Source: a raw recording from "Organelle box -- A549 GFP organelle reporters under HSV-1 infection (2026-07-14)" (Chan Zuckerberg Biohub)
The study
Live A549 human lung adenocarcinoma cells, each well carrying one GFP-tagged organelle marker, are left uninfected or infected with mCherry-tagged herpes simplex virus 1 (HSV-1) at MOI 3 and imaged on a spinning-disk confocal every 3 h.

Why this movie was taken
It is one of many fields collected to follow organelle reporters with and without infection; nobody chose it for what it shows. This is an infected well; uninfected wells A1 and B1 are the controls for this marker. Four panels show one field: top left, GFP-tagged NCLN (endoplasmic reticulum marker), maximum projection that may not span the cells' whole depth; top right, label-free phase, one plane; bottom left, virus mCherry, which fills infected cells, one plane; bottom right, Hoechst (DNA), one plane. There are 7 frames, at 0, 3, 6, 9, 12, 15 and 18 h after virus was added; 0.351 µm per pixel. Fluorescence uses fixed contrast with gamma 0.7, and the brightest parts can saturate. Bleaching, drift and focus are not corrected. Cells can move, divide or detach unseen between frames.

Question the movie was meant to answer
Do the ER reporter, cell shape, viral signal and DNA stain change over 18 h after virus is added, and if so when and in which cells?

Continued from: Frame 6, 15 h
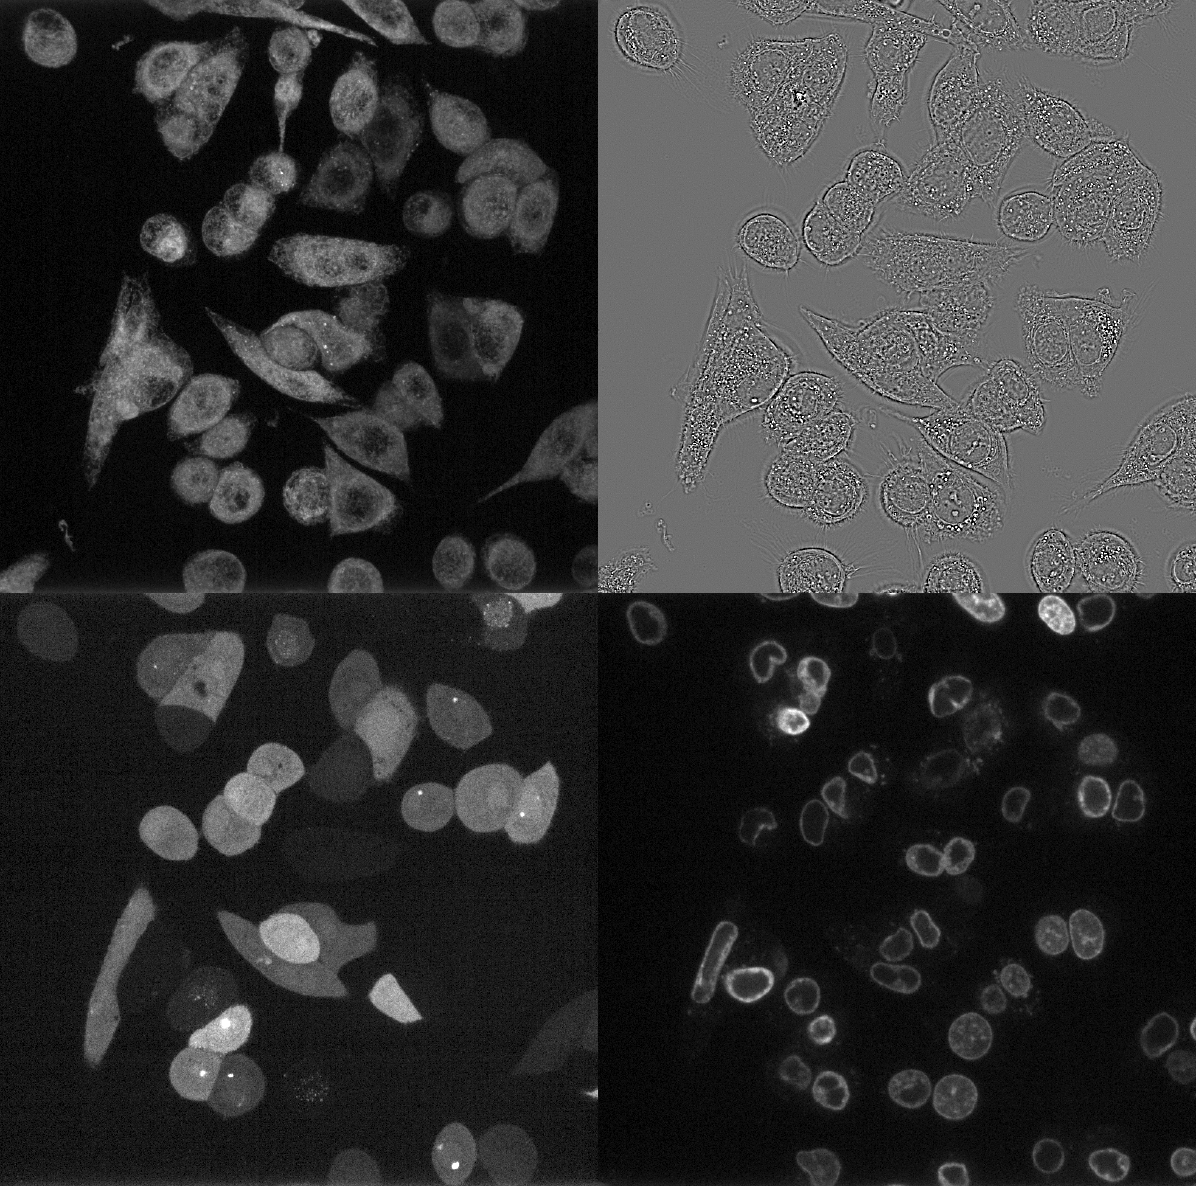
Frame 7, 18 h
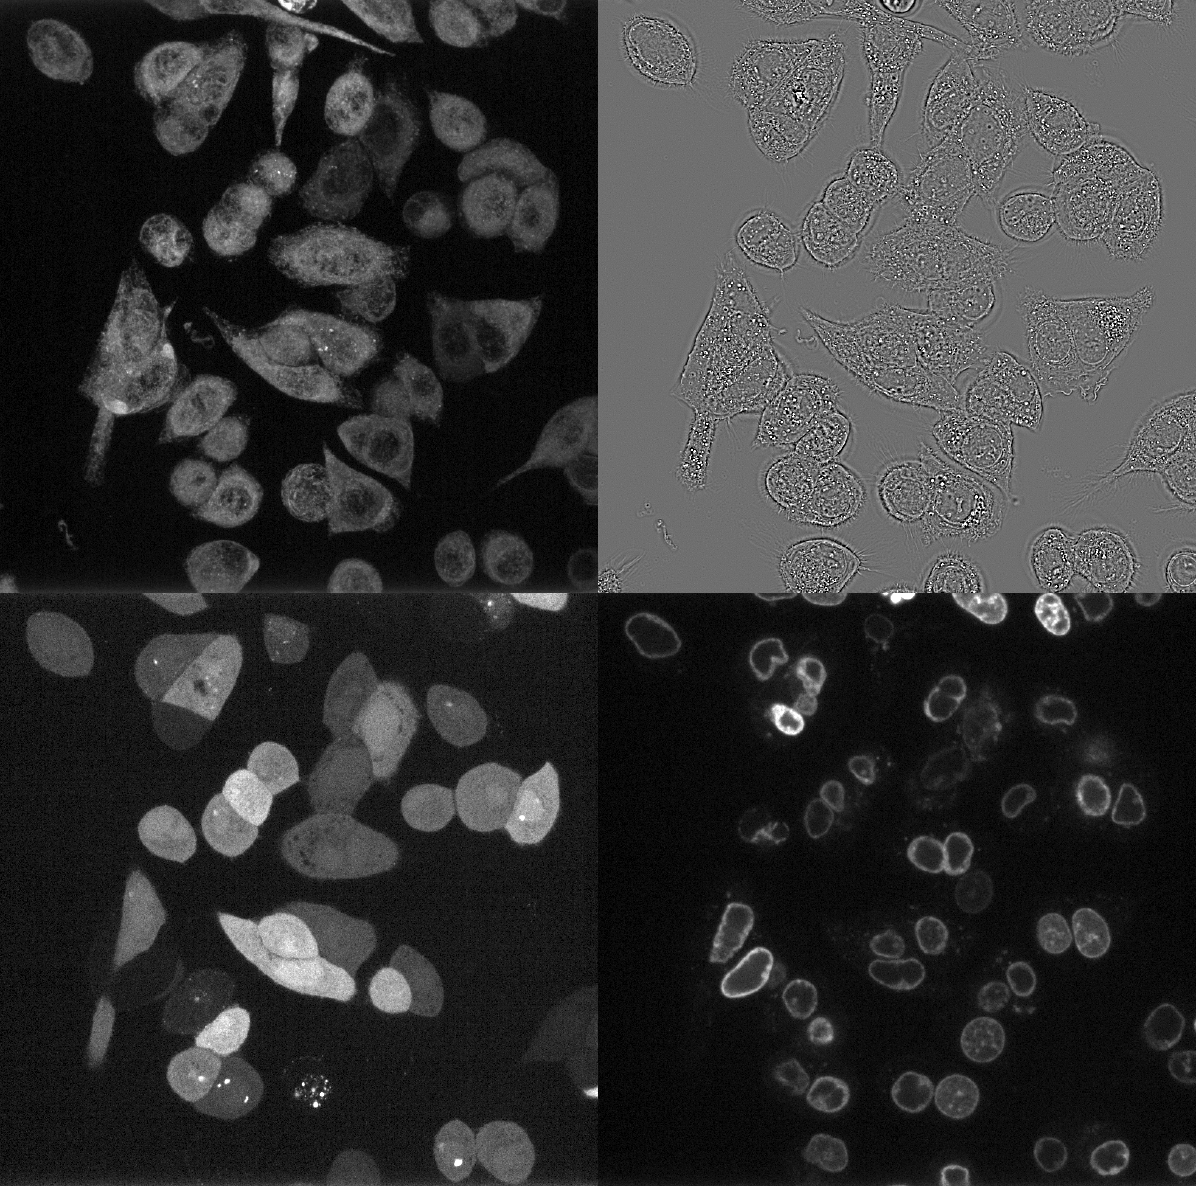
Late-phase viral expression is now filling the cells that lagged, and over thirty cells are positive. The flat central "pair" has gone from barely detectable to clear mCherry within one continuous outline, so it is probably one binucleate cell. It filled after both nuclei hollowed, again placing remodelling before bulk reporter. The cell beside the left spindle, hollow since 12 h, still has only a trace, so the two can stay apart for at least 6 h. The neighbour above the binucleate cell and the central spindle have also brightened. In the small pair to the spindle's right, one nucleus changed from textured to rimmed as its cell turned positive. In the lower pair, puncta over the left nucleus have become bright and coarse without diffuse mCherry, and that nucleus now looks hollower.

The flat right-hand pair remains textured and negative, yet its NCLN signal is less than half that at 0 h and its ER footprint is smaller, changes uninfected fields do not show. These cells are therefore not simply untouched.

Several bright foci seen at 15 h have dimmed or vanished, so they are mobile or transient, or have left the single plane.

NCLN persists, but in the isolated left ball its dense mass has loosened into a lacy network with rounded voids while its Hoechst crescent has become strips, possibly advanced ER and nuclear damage. Most infected cells remain attached at 18 h.

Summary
HSV-1 is known to replicate its DNA in the nucleus while using the ER and nuclear envelope to make membrane proteins and virions. At 0 h these A549 cells are spread, with NCLN filling the cytoplasm and textured oval nuclei. By 3 h many draw in or round up, and ER leaves some thin margins, before any mCherry is detectable. At 6 h about four cells make faint mCherry. By 9 h about twenty do, and many of their nuclei show a Hoechst rim around a dim interior, consistent with replication compartments pushing chromatin outward. Expression then spreads unevenly: nearly thirty cells are positive at 12 h, and laggards such as the flat central binucleate cell hollow their nuclei by 15 h and fill by 18 h. NCLN persists but dims and becomes coarse, lacy or massed in some cells. Rounding partly reverses, most infected cells stay attached, and several flat cells remain textured and mCherry-negative.

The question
All four readouts change. mCherry appears at 6 h and spreads through 18 h, while hollow nuclei become common from 9 h, mainly in positive cells or cells that turn positive later. Cell shape changes earliest, by 3–6 h. NCLN-covered area falls from 62 to 35% of the field by 18 h, and also falls in two other infected fields; in three uninfected fields from A1 and B1 it rises, cells stay flat and nuclei stay textured. Contraction is therefore tied to virus exposure, although it includes mCherry-negative cells and partly reverses. NCLN redistributes at 3–6 h and coarsens in some infected cells from 9–12 h, most clearly in the isolated left ball at 18 h. Its signal per covered area falls about 48% by 18 h, against 12–25% in the uninfected fields, so bleaching explains only part. Reduced synthesis is a candidate, since the HSV-1 vhs protein is known to degrade host mRNA (PMC10317221), but a projection of uncertain depth cannot prove ER loss.

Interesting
1. Nuclei hollow before mCherry fills the cell, as in the central binucleate cell (15–18 h) and the cell beside the left spindle, hollow from 12 h with only a trace at 18 h. The reporter may lag behind genome replication. I am fairly sure of the order, less of the cause. Test: image a live replication-compartment marker such as tagged ICP8 every 15 min, with and without a viral polymerase inhibitor.

2. In the left cell of the lower pair, mCherry puncta over the nucleus became bright and coarse without diffuse filling (15–18 h). They could be capsid or replication-site assemblies, or aggregates. The pattern is clear; its identity is a guess. Test: identify the tagged viral protein, then stain for capsid and ICP8 in z-stacks.

3. Several flat cells beside infected ones, including the right-hand pair, stay textured and negative. At MOI 3, random uptake would leave about 5% uninfected. Yet the pair's NCLN falls by about 57% and its ER footprint by over a third, more than in any uninfected field, so stalled infection, an effect of incoming virus or a signal from neighbours fit better than simple escape. Confidence in any one is low. Test: stain for ICP4 and viral genomes, and follow these cells longer with interferon signalling blocked.

